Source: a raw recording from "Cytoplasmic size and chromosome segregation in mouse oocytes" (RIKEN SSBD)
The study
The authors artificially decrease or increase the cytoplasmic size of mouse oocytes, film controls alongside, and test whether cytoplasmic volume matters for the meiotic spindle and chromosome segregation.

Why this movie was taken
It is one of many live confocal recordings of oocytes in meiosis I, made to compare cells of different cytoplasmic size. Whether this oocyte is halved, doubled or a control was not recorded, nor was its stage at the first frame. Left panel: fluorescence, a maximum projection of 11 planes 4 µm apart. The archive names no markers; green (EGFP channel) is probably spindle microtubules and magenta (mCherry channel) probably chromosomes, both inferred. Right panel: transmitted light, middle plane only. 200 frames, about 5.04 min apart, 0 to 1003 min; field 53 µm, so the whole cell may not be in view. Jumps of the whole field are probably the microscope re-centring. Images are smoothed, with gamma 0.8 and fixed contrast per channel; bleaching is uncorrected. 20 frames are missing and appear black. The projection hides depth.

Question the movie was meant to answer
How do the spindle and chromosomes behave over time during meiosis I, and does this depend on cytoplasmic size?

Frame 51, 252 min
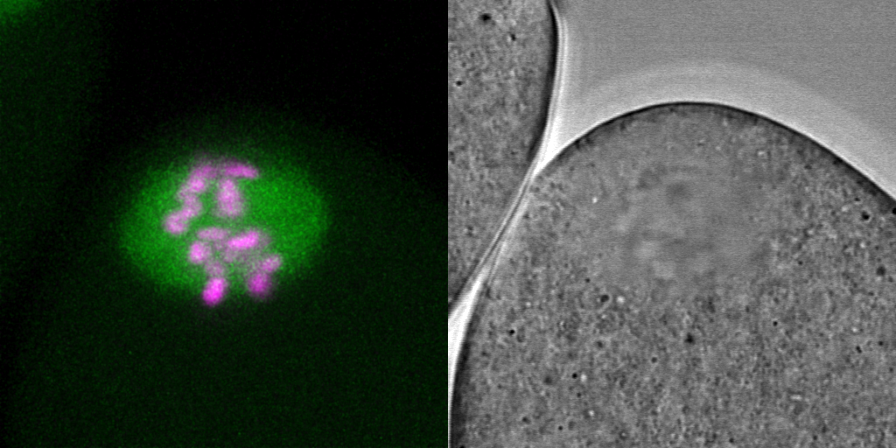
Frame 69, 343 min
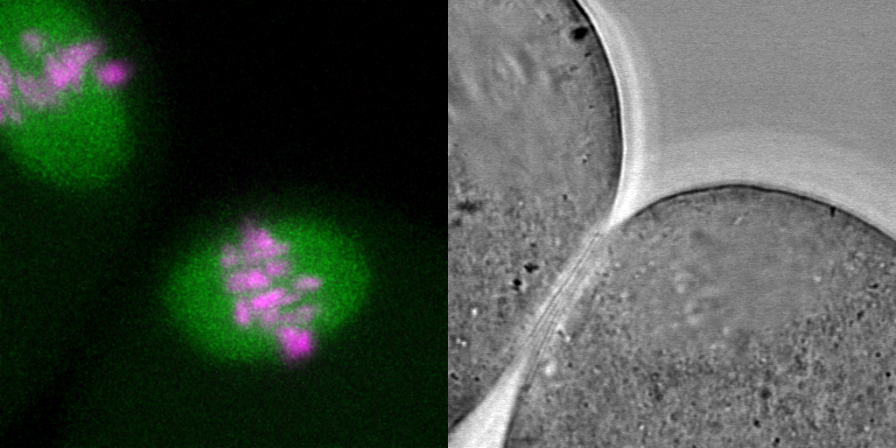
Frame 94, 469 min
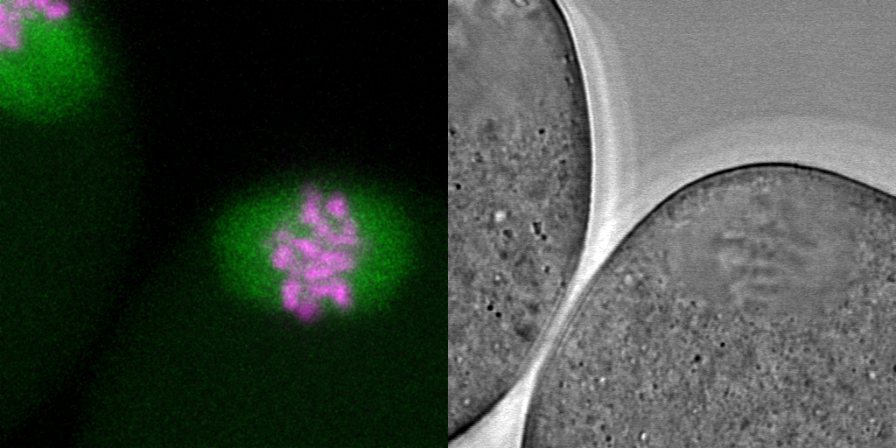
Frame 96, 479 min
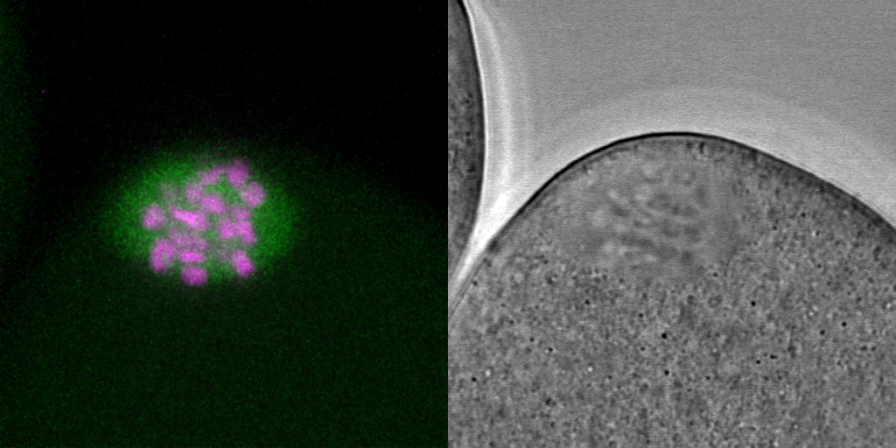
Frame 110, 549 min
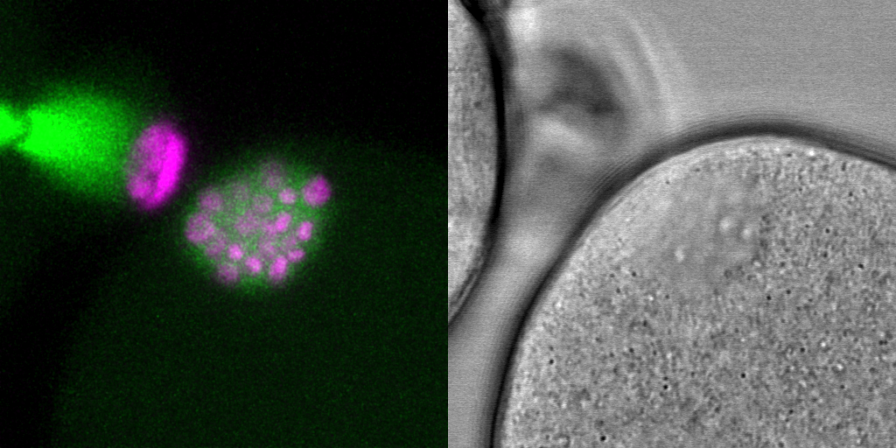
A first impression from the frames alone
Anaphase I comes at least 13 hours after nuclear breakdown, although the plate stayed organized for hours. Seen: condensed chromosomes within microtubule signal were already present at 181 min, and chromosomes first spread poleward at 973-978 min. The original oocyte, in the same dish and light, divided about seven hours after breakdown. Known: 7-9 hours is usual in mouse oocytes (PMC6168559), and one unaligned bivalent can sustain the checkpoint in halved oocytes (PMC3220673). Inference: the delay belongs to this cell rather than to the culture, and it ended, so it was not a permanent block. Its cause could be checkpoint signalling, slow Cdk1/APC/C dynamics, altered cytoplasmic volume or damage from manipulation or light.

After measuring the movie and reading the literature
One egg cell divided hours after its neighbour
One of two touching mouse egg cells took at least 13 hours to reach its first meiotic division while its neighbour took about 7, but slow egg cells are known from ordinary cultures and one of three other recordings also shows a late one.

What cannot be tested comes first: this oocyte's size group, checkpoint state and APC/C activity were not recorded, so the cause of its delay is unknown. The timing itself can be checked.

A mouse oocyte resuming meiosis loses its nucleus, builds a spindle and usually separates homologous chromosomes 7-9 h later (PMC6168559). Cell 1 loses its nucleus between 66 and 76 min and divides from about 494 min, about 7 h. Its touching neighbour, cell 2, enters the field with condensed chromosomes at 176-181 min. Its chromosomes remain together until 968 min and have spread poleward at 978, with long-axis spread rising from 3.4 to 8.7 um in five frames. That is at least 13.2 h. No black gap exceeds two frames, and sampled views show the same cell throughout.

Projection cannot produce this delay: one chromosome set persists and its separation is filmed. Projection does hide alignment. The plate is seen from the side until about 469 min; the spindle is then nearly pole-on until about 922 min, so 'plate organized' is unsupported for those 7.4 h.

Count: one of five oocytes timed divides at 13 h or more. A second, L4, was undivided more than 11 h after breakdown. The other three took about 7.0, 8.6 and 7.4 h. So the delay is not field-wide, but lateness is not unique to this cell.

Slow division is known. In PMC4418673, control oocytes had polar bodies in about 60% at 12 h, 65% at 14 h and 78% at 20 h. Those are cohorts, not tracked cells, and other controls are tighter: 9 h 22 min +/- 47 min in PMC3898714. Whether 13 h is unusual in the present dataset is therefore undecided; it is not new.

For cause, measurements conflict. Rim chromosomes in cell 2 and L4 favour a checkpoint hold, but on-time cell 1 also had one, and side-view plate width is the same in cell 2 (8.9 um), late L4 (8.8-9.6) and on-time L6 (9.0). Arc radii are smaller in both late cells (about 33 and 28-34 um, against 33-38), which could favour reduced volume, but cell 1 itself gave 28-36 um as it deformed, so this is not reliable. Halved oocytes kept normal timing in PMC3220673. Damage is possible, though the imaged neighbour divided on time.

The source paper, Kyogoku and Kitajima 2017, was read only as an abstract. The observation is real; what it adds is one more tracked slow oocyte.

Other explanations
These are possible causes and can overlap with the best description.
(a) Checkpoint hold by poorly attached chromosomes (about 35%). For: rim chromosomes in cell 2 (frames 60-90); a persistent outlying chromosome in L4. Against: cell 1 also had a rim chromosome at frames 70-90 and divided on time; plate width in cell 2 (8.9 um) equals that of on-time L6 (9.0 um). Needs Mad2 imaging; cannot be run.
(b) Altered cytoplasmic volume (about 20%). For: cell-size study; no zona visible around the touching cells; cell 2 arc radius about 33 um against 36 for cell 1; late L4 also has low fits, 28-32 um, against 33-38 for on-time L1 and L6. Against: arcs are partial and deformable: cell 1 itself fits 28-31 um at frames 24-28, and L4 gives 33.7 um by another method; halved oocytes containing chromosomes kept normal timing in PMC3220673. Needs recorded size; cannot be run.
(c) Manipulation, injection or light damage (about 20%). For: imaged every 5 min. Against: imaged neighbour divided on time; cell 2 was outside the field until about 176 min. Needs unimaged controls.
(d) Identity swap (under 2%): no gap over 2 frames, same position and outline.
(e) Earlier anaphase hidden by pole-on view (under 2%): separation of one set is seen only from 973 min.

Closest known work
Nearest: PMC4418673 (opened): control oocytes continue to extrude polar bodies between 12 and 20 h after breakdown. Same: late division without a known perturbation. Differs: cohort scoring, not tracked cells. Left as new: only one more tracked example.
PMC3220673 (opened): one bivalent sustains the checkpoint in half oocytes, restoring normal timing; it does not show a 13 h delay.
PMC3898714 (opened): control 9 h 22 min; checkpoint-dependent delay to 11 h 48 min after cohesin cleavage; a deliberate perturbation.
PMC12457643 (opened): severe delay or block of anaphase in Kif11-haploinsufficient oocytes, with poor biorientation at the outer plate; a genetic cause.
PMC6168559 (opened): anaphase and extrusion at 7-9 h.

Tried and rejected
Plate width as a sign of unaligned chromosomes: no separation of late from on-time cells; it counts against rival (a) but is blind during pole-on views and to attachment state. Volume from circle fits: cells exceed the field and deform; many texture/edge fits failed with residuals over 20 px, and the method could not assign size groups. Automatic tracking alone as proof of identity: rejected. Apparent spindle shrinkage after 479 min as microtubule loss: pole-on rotation fits better, since length recovers within a few frames and L1 and L6 show similar end-on views, but the maximum projection does not prove it. Exact breakdown of cell 2: unrecoverable; its plate at about 252 min against cell 1's at about 368 min suggests breakdown well before 176 min (inference).

